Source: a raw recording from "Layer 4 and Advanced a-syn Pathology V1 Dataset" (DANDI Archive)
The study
Alpha-synuclein preformed fibrils, which seed Lewy-like aggregates, were injected into mouse primary visual cortex (V1), and neuronal calcium was imaged there in vivo: layer 4 at 3-6 months after injection, and another mouse line at an advanced stage.

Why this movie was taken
It is one of many runs collected to follow V1 activity after injection, not picked for what it shows. Live Scnn1a-Cre:GCaMP8s mouse 1420, 4 months after injection; whether it got fibrils or was a control is not stated. The run is labelled DG, read as drifting gratings; stimulus times are not stored. Two-photon imaging of GCaMP8s, targeted mainly to layer 4 excitatory neurons; it brightens when they fire and does not label aggregates. Left: fluorescence, fixed contrast. Right: same field, dF/F above each pixel's 30th percentile in this clip, 0% (black) to +112% (white), so decreases do not show; speckle is noise, embossed edges are tissue motion. Raw rate 10 Hz, 4 frames averaged: 0.4 s per movie frame, 150 frames, 0-59.6 s, an excerpt (raw frames 209-808 of 1500). Rigidly aligned and smoothed; bleaching not corrected. Scale not recorded; view may be rotated or mirrored.

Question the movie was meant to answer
Which cells change in brightness during the run, when, and are the changes shared or independent between cells?

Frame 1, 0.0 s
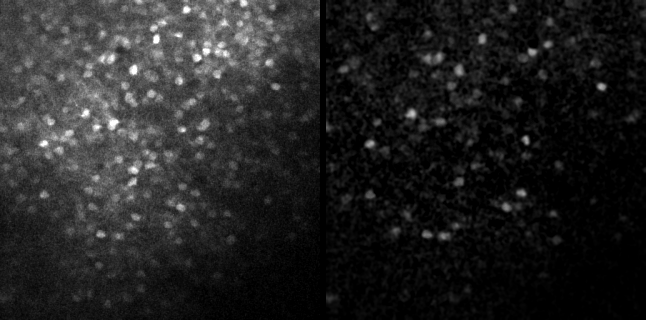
The tissue is primary visual cortex in a live mouse, where Scnn1a-Cre directs GCaMP8s mainly to layer 4 excitatory neurons. These cells receive visual input from the thalamus, amplify it through connections with one another and pass it mostly to layer 2/3. When one fires, calcium enters through voltage-gated channels, binds the sensor and brightens the soma; pumps then clear it, so each signal outlasts its spikes. The run probably uses drifting gratings, which in normal V1 drive different subsets of cells according to orientation and direction. The wider study asks whether seeded alpha-synuclein aggregates alter such activity, but this mouse's treatment is unknown and aggregates are not labelled.

At the start the network is already sparsely active: a few dozen scattered somata stand above their own baselines, the strongest well separated, though one adjacent pair is raised together. Many cells that are bright in raw fluorescence are nearly dark in dF/F, so their brightness probably reflects sensor level or resting calcium rather than current firing. The neuropil between somata shows little rise, which argues against a strong field-wide surge now. Whether the active cells were recruited together needs later frames; uncorrected bleaching could also slightly inflate early values.

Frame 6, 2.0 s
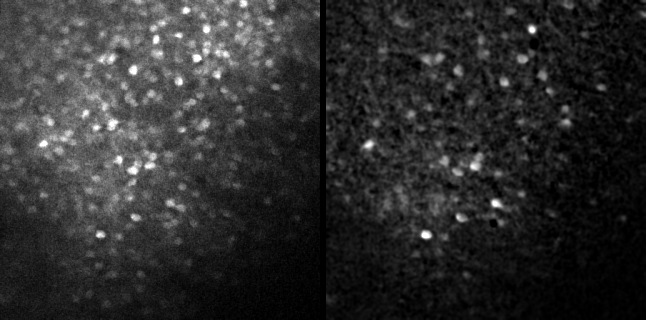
The layer 4 network passes its activity from one subset of neurons to another while the left-most of the strong cells stays high. At first a few neurons near the middle of the field climb: the brightest peaks at about 0.8-1.2 s and has mostly faded by 2.0 s, as expected when firing stops and calcium is cleared. Between 1.2 and 1.6 s a different set rises almost together: a cell that was only faint before, now among the strongest, two neurons not far from it and a small central cluster, with another isolated cell toward the opposite side.

The neuropil also rises from about 1.2 s, most clearly among the late-recruited cells, probably because labelled dendrites and axons became active with them. A near-synchronous onset in selected cells suggests shared input, perhaps a new grating favouring differently tuned neurons, but spontaneous or arousal-linked activity fits too. Slight tissue motion could contribute to the diffuse rise, though not readily to these separated somatic signals.

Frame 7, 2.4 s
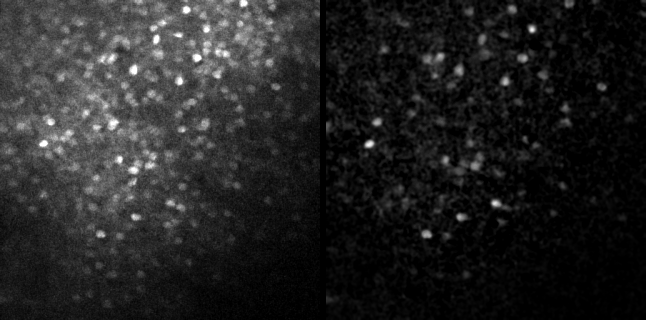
The shared burst is subsiding, but individual layer 4 neurons leave it at different rates. The strongest of the late-recruited cells, at the lower edge of the active group, has dimmed clearly within 0.4 s, and the central cluster has fallen with it, although one cell beside that cluster holds its level. Partial loss over this time fits reduced firing while calcium is pumped out and the sensor releases it, so these somata still glow from earlier spikes.

The neuropil falls across much of the field too, probably because fewer labelled dendrites and axons are active. A small focus shift could add to such a broad drop, but would not readily explain cells going opposite ways: the left-most strong neuron stays high, and a neighbour that was faint at 2.0 s now rises sharply. That points to cell-specific drive on top of a shared component, perhaps different tuning within one stimulus, though spontaneous firing is equally possible.

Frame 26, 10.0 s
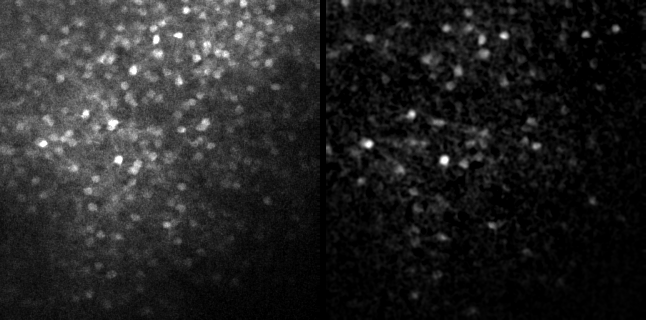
Layer 4 activity moves through different groups of neurons, with quiet moments between. By 3.6 s the neuropil has gone nearly dark, yet a tight group in the upper field, including an adjacent pair and a cell just below it, is already rising. By 4.8 s several of that group are the strongest cells and the neuropil has risen again; by 6.4 s most have faded. The neuropil is low at 7.6 s, then rises at 8.8 s with other neurons, one in the left-centre and one higher up. A central neuron, raised at 6.4 s, dips and becomes the brightest at 10.0 s.

The neuropil rises thus recur every few seconds with different leading cells, as successive gratings might produce, but arousal or spontaneous events fit too, and tissue motion probably adds to the diffuse signal at 8.8-10.0 s. The left-most neuron dims around 3.6-4.8 s but recovers. GCaMP8s clears too fast for leftover calcium to explain this, so it probably keeps firing across these events.

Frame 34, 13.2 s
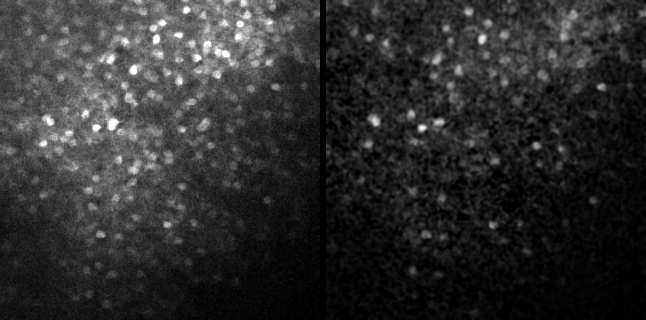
Layer 4 goes through another quiet phase in which individual neurons keep firing, then enters a new shared rise. The central neuron that led at 10.0 s is much dimmer by 11.2 s, while a neuron in the upper field peaks briefly at 10.4 s. By 11.2 s two upper neurons and one lower in the field have strengthened; they stay raised through 12.0 s although the neuropil is nearly dark, so their sustained signals probably reflect continued firing without broad recruitment. The left-most neuron now fades, while one just above it rises by 12.0 s and another toward the centre by 12.8 s.

The neuropil brightens from 12.8 s and spreads by 13.2 s, most strongly around the dense upper group, without a matching jump in the strongest somata. Many weakly active processes and out-of-focus cells probably contribute. Broad rises near 1.2, 4.8, 8.8 and now 13 s, roughly 4 s apart, favour repeated stimuli: four other drifting-grating runs of this dataset carry the same 4 s rhythm, whereas a spontaneous-activity run from another mouse does not. A focus shift is a poor explanation here, because the somata are at their sharpest and well aligned at 13.2 s.

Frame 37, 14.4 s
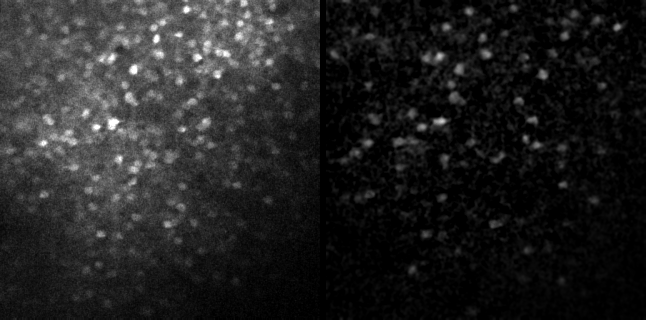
The layer 4 network leaves the broad rise and settles into sparse firing by a reshuffled set of neurons. The neuropil falls from 13.6 s and is nearly dark by 14.4 s, so the diffuse event was brief. As it fades, neurons join one after another: one on the right of the upper group climbs by 13.6 s and stays raised, others below and to its left appear by 14.0 s, and another near the upper centre by 14.4 s. Cells that led at 13.2 s decline, including the neuron just above the left-most one and a bright upper neuron. In the central adjacent pair, one cell dims while its partner stays high, so even neighbours fire independently.

A common stimulus could produce this, with layer 4 cells differing in latency or preferred grating phase, but spontaneous firing fits too. A brief focus shift may have added to the diffuse signal, and residual motion distorts some cell outlines, so the faintest new cells are uncertain.

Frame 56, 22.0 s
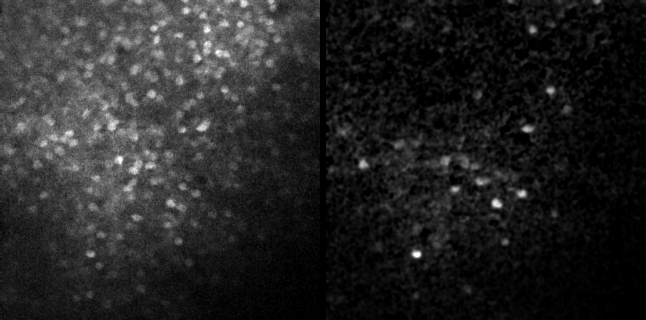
Layer 4 falls nearly silent, then answers two broad drives about 4 s apart with groups of neurons mainly central, right-hand and lower in the field rather than in the dense upper group. By 15.6-16.4 s most cells active at 14.4 s have faded and the neuropil is dark, although a neuron at the left edge stays high through 16.8 s.

The neuropil then rises across the field at 17.2-18.0 s. Within it, at 17.6 s, a right-of-centre neuron and another above and to its right jump together from almost nothing to near the top of the range, and a central group joins. The diffuse signal is gone by 18.4 s while these somata still glow, so their firing outlasts it or their calcium is still being cleared. From 18.8 to 20.4 s the network is at its quietest yet, with the right-hand pair decaying slowly.

A second diffuse rise starts by 21.2 s. By 22.0 s the pair is raised again, and a lower neuron, now the strongest, and several central ones join.

The 4 s spacing continues the earlier rhythm, and the partial reuse of cells suggests successive stimuli with some shared preferred neurons. Motion may add to the diffuse signal at 22.0 s, but hardly explains isolated somatic rises.

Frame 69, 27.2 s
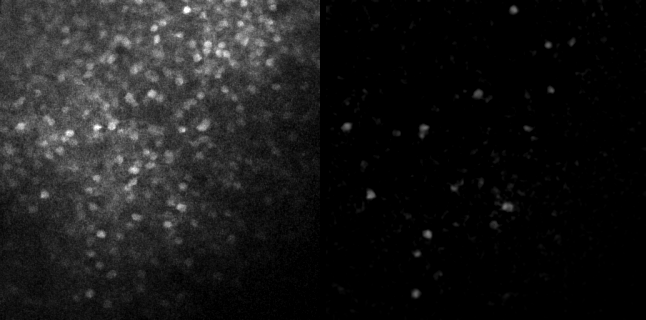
Layer 4 hands activity from the central and lower group to a more scattered set, then quiets. Between 22.0 and 24.8 s most central cells fade at different rates. The strongest lower neuron stays high through 23.6 s, is nearly dark at 24.8 s and returns weakly at 25.6 s, so it probably paused and fired again. Meanwhile a left-edge neuron rises by 22.8 s, a left-central one by 23.6 s and an upper-central one by 25.6 s. These outlast the brief neuropil rise at 25.6 s, which suggests continued firing.

The right-of-centre neuron and the one above it, both active at 22.0 s, dim and then rise together at 25.6 s. Their repeated pairing suggests shared input or similar tuning, while two lower neurons that peak near 26.4 s are recruited separately. The 3.6 s gap loosely fits the earlier rhythm, but a weaker diffuse rise at 23.6 s does not. Motion may contribute to both diffuse rises. By 27.2 s the neuropil is dark and the remaining somata are dimming.

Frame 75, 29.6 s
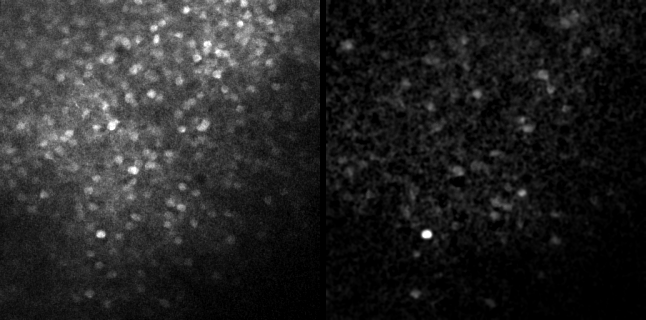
Layer 4 leaves the quiet phase unevenly: one lower-left neuron builds to the strongest signal in the field while several others drop out. Its soma is only moderately raised at 27.2 s, brightens by 28.0 s, holds, then climbs again to the top of the display range at 29.6 s. This stepwise rise suggests repeated bursts whose calcium adds up faster than it is cleared. The left-central neuron stays active through 28.4 s but fades by 29.2 s, as do left-edge cells, while the upper-central neuron peaks near 28.8 s. A lower-right cluster also rises together at 28.8 s and mostly fades by 29.6 s, leaving one member bright, so shared recruitment ends cell by cell.

The neuropil stays low at 28.0-28.4 s, then spreads from 28.8 s to a broad rise at 29.6 s, when the right-hand pair also brightens again. This falls on the 4 s rhythm. The tissue stays well aligned and sharp through these frames, so motion is unlikely to have produced the diffuse signal, and renewed activity in many fine processes is the better reading. A dark-and-bright edge on one central cell at 29.6 s remains hard to interpret.

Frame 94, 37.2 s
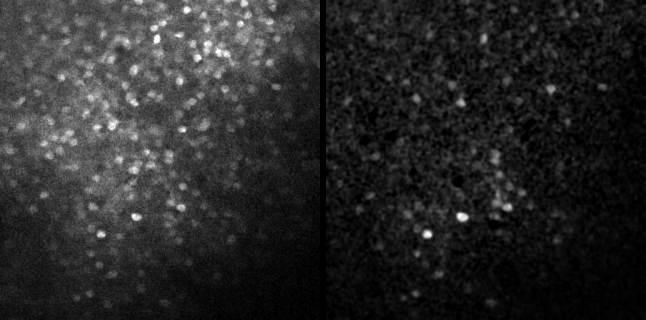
Layer 4 activity now centres on a few lower neurons that fire in separate episodes rather than staying active together. The lower-left neuron weakens from its 29.6 s peak by 30.8 s and is faint at 32.0 s, just as another neuron above and to its right reaches the top of the range. At 33.6 s the lower-left neuron is suddenly strong again, and a lower-right cluster has joined. The second neuron is nearly dark at 34.8 s but jumps back to the top by 37.2 s. Such off-and-on signals need new spikes, not just slow calcium clearance. One lower-right cell stays high from 34.8 to 36.0 s, with little neuropil signal, so it probably keeps firing.

The neuropil rises broadly at 33.2 s, most visibly over the upper field, and within 0.4 s the upper part fades while a patch around the newly active lower neurons brightens. That sequence suggests a shared drive followed by local recruitment. It rises broadly again at 36.8-37.2 s. Both events keep the roughly 4 s rhythm, supporting repeated drive with different cells responding each time, and the tissue stays aligned during them, so motion is a minor factor.

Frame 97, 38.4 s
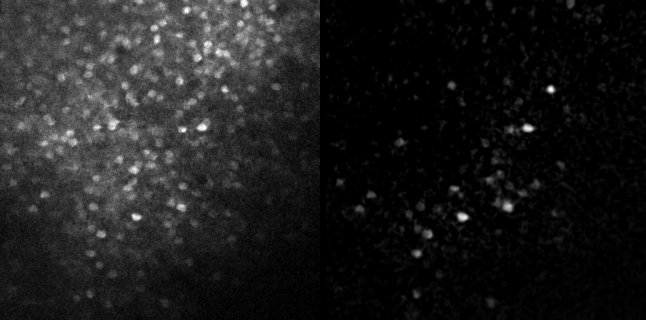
Layer 4 comes out of the broad rise with its active set partly replaced: two right-hand neurons join while some earlier ones drop out. The upper of the two, already moderately raised at 37.2 s, is near the top of the range by 37.6 s. The lower one goes from undetectable to clearly raised in the same 0.4 s and climbs further by 38.0 s. Both stay high at 38.4 s, so they probably keep firing. They are the same pair that rose together at 17.6, 22.0, 25.6 and 29.6 s, each time on the 4 s rhythm, which strengthens the case for shared input or similar tuning. Their link is not rigid: at 33.6 s only the upper one responded clearly.

The lower-left neuron fades steadily through 38.4 s while a cell below it rises at 37.6 s, and the strong neuron between the lower groups stays high. A lower-right cell dips, then recovers by 38.4 s.

The neuropil eases at 38.0 s and is nearly dark at 38.4 s. The tissue does not move appreciably over these frames, so this fall probably reflects fewer active processes rather than tissue settling.

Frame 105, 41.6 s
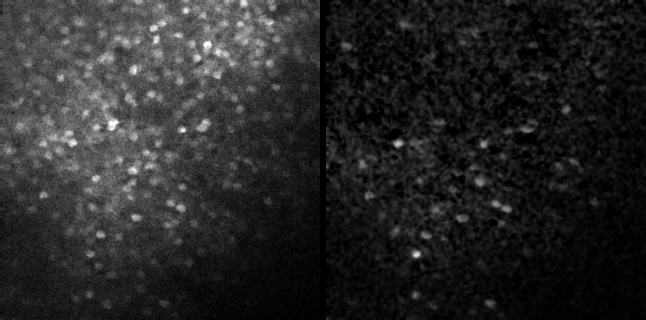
Layer 4 sinks into a quiet phase, then recruits a different set of neurons as a broad signal returns. The right-hand pair dims together by 38.8 s and is nearly dark at 39.6 s, again behaving as a unit. The strong lower neuron also fades, leaving a lower-right cell as the brightest through 40.4 s. With almost no neuropil signal around it at 39.6 s, that cell probably keeps firing on its own drive.

A left-central neuron reappears by 40.4 s and strengthens through 41.6 s. By 41.2 s a central cell, the lower-right cell's immediate neighbour and a neuron low in the field have also risen, the last becoming the strongest. Another central cell joins at 41.6 s.

The neuropil rises weakly at 40.0 s and broadly from 41.2 s, about 4 s after the last broad event, which again fits repeated drive. The field shifts and some outlines are embossed, however, so motion probably inflates the diffuse rise and makes faint new cells uncertain.

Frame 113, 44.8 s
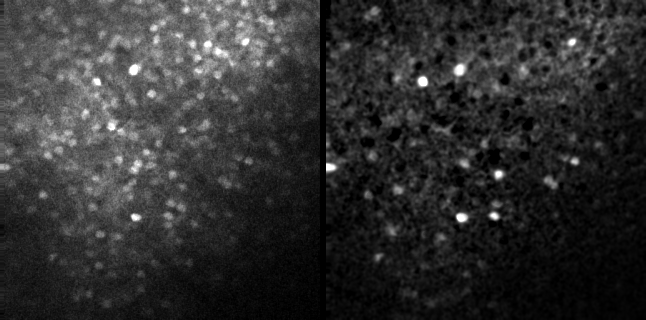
Layer 4 drops into a quiet phase, then builds a new active set one neuron at a time before a broad signal returns. The left-central neuron and the low neuron that led at 41.6 s fade by 42.8 s, as an upper-left and a lower-central neuron strengthen. Both stay raised through 43.2 s with little neuropil signal and are stronger at 44.8 s, so they probably keep firing. By 43.6 s an upper-right and a central neuron join, and by 44.4 s the lower-central cell's neighbour and a small central cluster. That cluster has partly faded by 44.8 s, just as an upper-central neuron jumps to the top of the range.

The neuropil rises from 44.4 s, again about 4 s after the last broad event. Many somata now stand out as dark holes in it, so they did not share the rise. They may simply be silent, but several were brighter in raw fluorescence at 41.6 s, so a focus shift probably contributes. The left-edge neuron is less certain because alignment smears that border.

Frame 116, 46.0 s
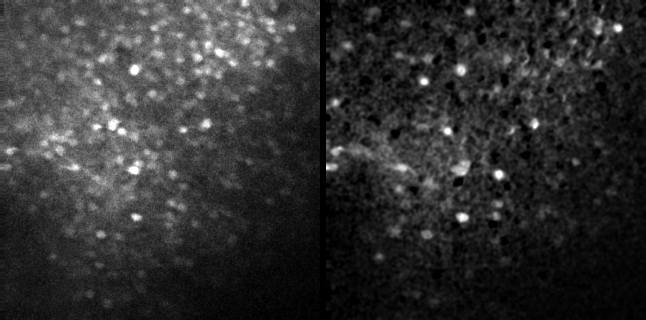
Layer 4 replaces part of its active set while the broad rise lasts, rather than quieting as a whole. The upper-left and upper-central neurons stay high through 45.6 s and begin to weaken by 46.0 s, consistent with reduced firing and calcium clearance. The lower-central cell's neighbour fades sooner, and two right-hand cells also drop out, while the lower-central neuron and a central neuron above and to its right stay strong, probably through continued firing. A left-central neuron appears at 45.2 s and is strong by 45.6 s, when a right-of-centre neuron and a central adjacent pair also rise. A far upper-right neuron strengthens by 46.0 s. This staggered turnover suggests different latencies or grating-phase preferences, or simply independent firing.

The neuropil stays raised but patchy, in the largest and longest diffuse rise so far. The imaged plane is displaced at the same time: at 45.2 s more than a quarter of the somata have lost at least 30% of their contrast, against under a tenth usually. The diffuse signal is therefore inflated, and a few bright cells that were scarcely visible before may have moved into view rather than started firing. A movement of the animal with raised arousal could do both. The slanted band near the left edge at 46.0 s borders a shadowed region, so tissue shift probably contributes there too.

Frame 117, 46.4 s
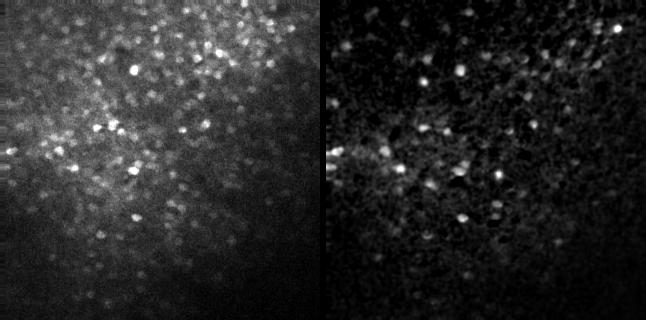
Layer 4 comes out of the broad rise while a local group of left-side neurons is still being recruited. Two somata, one beside the left-central neuron and one farther toward the left edge, go from barely detectable to clearly raised within 0.4 s, and a third below them strengthens. All but the last also brighten plainly in raw fluorescence, so new spiking is the likely cause. The left-central neuron itself dims, so its neighbours are not simply following it. Tuning, response latency or spontaneous firing could explain this handover.

The neuropil falls across most of the field, most completely in the upper half, while a little remains around the left group. The upper-left, upper-central and far upper-right neurons persist without it, so they probably keep firing. Much of the earlier slanted band now resolves into compact somata, so it was probably cells smeared by motion more than active processes. Tissue settling may therefore exaggerate the diffuse fall.

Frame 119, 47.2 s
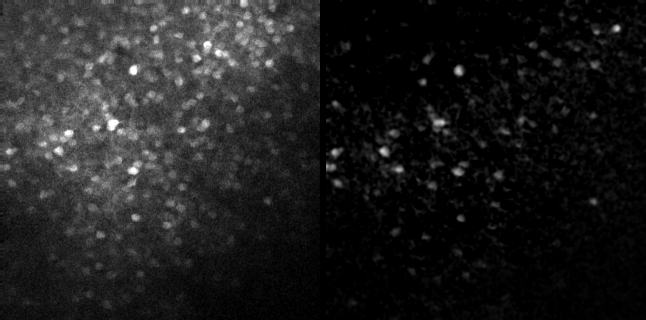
Layer 4 enters another quiet phase, in which most neurons wind down but a few are still being recruited. The upper-left, lower-central and right-of-centre neurons lose much of their signal over 0.8 s, as expected when firing drops and calcium is cleared. The neuropil goes nearly dark across the upper left and fades elsewhere.

Against this fall, a central neuron becomes clearly raised by 46.8 s and stays so, just as the cells on either side of it fade. A lower left-edge neuron and, weakly, an isolated one low on the right also rise, and another left-side neuron joins by 47.2 s. The left group recruited at 46.4 s already splits: the neuron beside the left-central one drops to a faint signal by 47.2 s, so its firing was a short burst, while the one farther toward the left edge stays strong, probably through continued firing. The left-central cell fades further. This late turnover looks cell-specific, perhaps reflecting response latency or a stimulus offset, though spontaneous firing fits too. The central cell has a bright baseline and distorted outline, so motion may exaggerate its rise.

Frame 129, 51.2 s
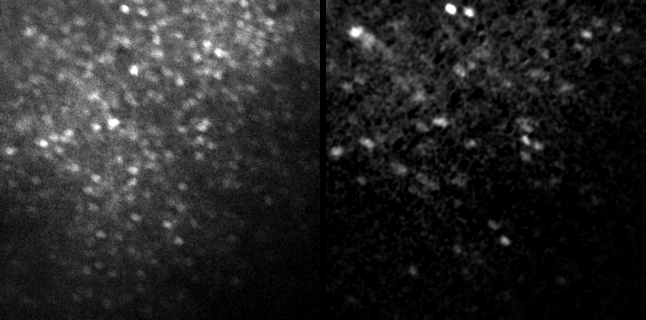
Layer 4 falls almost silent, then recruits one local group after another, ending with strong firing in the upper field. At 48.0 s nearly all somata and neuropil are dim. A right-of-centre cluster then builds from 48.4 s, and at 49.6 s an adjacent pair within it becomes very strong. One of that pair is the lower member of the right-hand pair seen earlier, and its upper partner jumps up in the same frame, so the two fire together once more. A left-side neuron is raised by 50.0 s. The central neuron, doubtful at 47.2 s, peaks at 50.4 s with a compact outline, so it probably fires. By 51.2 s the strong adjacent pair has dimmed while cells just below it stay raised, and two top-edge neurons and one at the upper left are now the strongest. These last three already stand out at 50.4-50.8 s in sharp frames, which supports new spiking.

The neuropil rises in the lower left and centre at 48.8-50.0 s, on the 4 s rhythm. A second rise over the upper field at 51.2 s comes too soon for it, is strong for only about 0.4 s, and coincides with blurred, embossed somata, so a brief tissue displacement is its more likely cause than a handover of drive.

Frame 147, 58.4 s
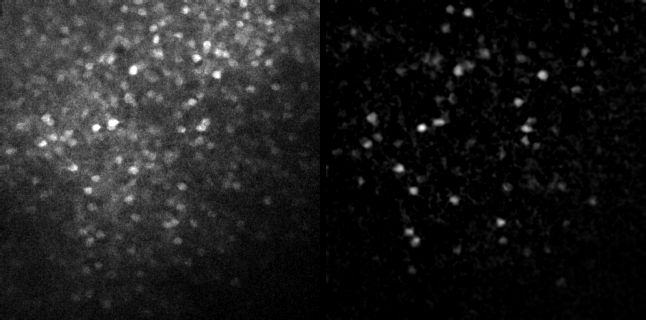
Layer 4 hands activity from the upper edge to a smaller set of persistently active neurons, then recruits a lower-left group. The upper-left neuron fades by 53.6 s and the top-edge pair weakens by 54.8 s. Meanwhile two neighbouring central neurons are strong by 52.4 s and stay raised for about 6 s, through a dark neuropil phase at 54.8 s, so they probably keep firing. One of them is the central neuron that was already strong at 50.4 s; the other joins only at 52.0 s. They are not locked together: the later one dips at 54.0 s and climbs back to the top of the range, while its partner holds its level. An upper-right neuron strengthens from 54.8 s and a nearby one by 56.0 s; both weaken by 58.4 s. A lower-left pair and a left-side neuron then stand out as the neuropil empties.

The neuropil rises weakly at 52.8-53.2 s and broadly at 57.2-57.6 s, both on the 4 s rhythm. Somata look sharper after 51.2 s, so refocusing may add to some gains, but hardly explains neighbours diverging.

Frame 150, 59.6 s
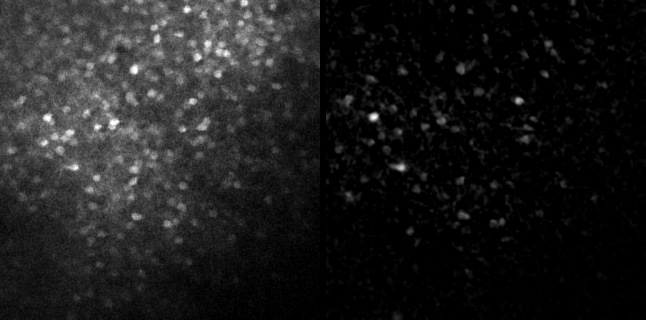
Layer 4 winds down to a few firing neurons as the excerpt ends. The central neuron that led at 58.4 s fades step by step to a faint signal, ending roughly 7 s of activity, and its partner, which had been strong since about 50 s, dims too. The upper-right neuron and the lower-left pair also decline, and a lower-right cell stays strong only through 58.8 s. This fits spiking that stops at different times, followed by calcium clearance.

Against this fall, a left-side neuron becomes strong by 58.8 s and stays so, while one below it and toward the centre remains raised, as does the neuron near the upper-right one. The first two are also bright in raw fluorescence, so continued firing is likely. Embossing and a stretched outline at 59.6 s make the faint new cells doubtful, and the neuropil only flickers.

Across the minute, broad rises recur every 4.0 s, which points to the gratings, but each cycle recruits a different mix of cells and individual neurons start and stop largely on their own. Without stimulus times or treatment, neither tuning nor a synuclein effect can be inferred.

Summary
In mouse V1, layer 4 excitatory neurons receive thalamic input, amplify it through local connections and pass it mainly to layer 2/3. Firing lets calcium in, which brightens GCaMP8s; clearance then dims it, with the signal halving in about 0.2 s in fly visual neurons (PMC10060165), so a soma that stays bright for seconds has probably kept firing.

Over this minute the network stayed sparsely active while its membership kept changing. Scattered neurons were raised at 0.0 s, and a different subset joined nearly together at 1.2-1.6 s. Broad neuropil rises then recurred every 4.0 s to the end (about 4.8, 8.8, 13.2, 17.6, 22.0, 25.6, 29.6, 33.2, 37.2, 41.6, 45.2, 49.6, 52.8 and 57.2 s), often separated by quiet phases, the deepest at 18.8-19.6, 39.6 and 48.0 s. Activity centred on lower neurons around 29.6-37.2 s, local left-side cells were recruited at 46.4 s and upper neurons led at 51.2 s. One central neuron stayed strong from about 50 to 58 s and a neighbour from 52.0 s. By 59.6 s only a few cells remained strong. The fixed period points to repeated gratings. The largest diffuse rise (43.6-46.4 s) coincided with a displacement of the imaged plane.

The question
The movie answers this largely. It shows which cells change and when: scattered somata rise at 0.0 s, a reshuffled set at 14.4 s, two lower neurons dominate at 37.2 s, left-side cells join at 46.4 s, and a left-side neuron leads at 59.6 s. The changes are shared in timing but mostly separate in membership. The 4.0 s rhythm accounts for about 40% of the neuropil fluctuation, and about a third of 200 bright somata carry it, against almost none at neighbouring periods. Yet with surrounding neuropil removed, the typical correlation between two cells is only about 0.04; 3% of pairs exceed 0.5, against 0.4% expected by chance. So small co-active groups exist within a largely independent population, and neighbours can diverge (14.4, 54.0 s). Tissue motion does not follow the 4 s rhythm, but it probably inflates the diffuse signal at 43.6-46.4 and 51.2 s. Decreases are hidden in the dF/F view. Without stimulus times or treatment, tuning and any synuclein effect cannot be judged.

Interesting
1. Neuropil rises every 4.0 s, often without matching gains in the strongest somata. Four other grating runs, from this and two other mice, show the same period, and a spontaneous run from another mouse does not. The timing relative to the run start agrees among those four runs but differs by nearly 2 s here. In layer 2/3, neuropil answers gratings more reliably than neighbouring somata (PMC5519560), so it may report the shared input while tuned cells respond selectively. Confidence is high for the period and moderate to high for a visual cause, since only one spontaneous run was compared. Test: recover the stimulus log and align it, and record running and pupil.

2. Two right-hand neurons rose together at about 5.6, 17.6, 21.6, 26.0, 29.6, 37.6 and 49.6 s, all on the 4 s rhythm (correlation 0.74). They may share thalamic input or tuning. The upper one responded nearly alone at 33.6 s and the lower one at 57.6 s, so they are not rigidly coupled. Confidence is moderate to high that they covary, low about why. Test: compute trial-by-trial correlations and tuning over the full run, then make paired recordings.

3. Some neurons stayed raised for seconds while the neuropil was dark, including the central pair around 54.8 s. This could mean prolonged drive, recurrent excitation or altered excitability. Confidence is moderate for sustained firing, low for the cause. Test: cell-attached recording, blank-screen runs, and comparison of fibril-injected with control mice, with aggregates stained afterward.

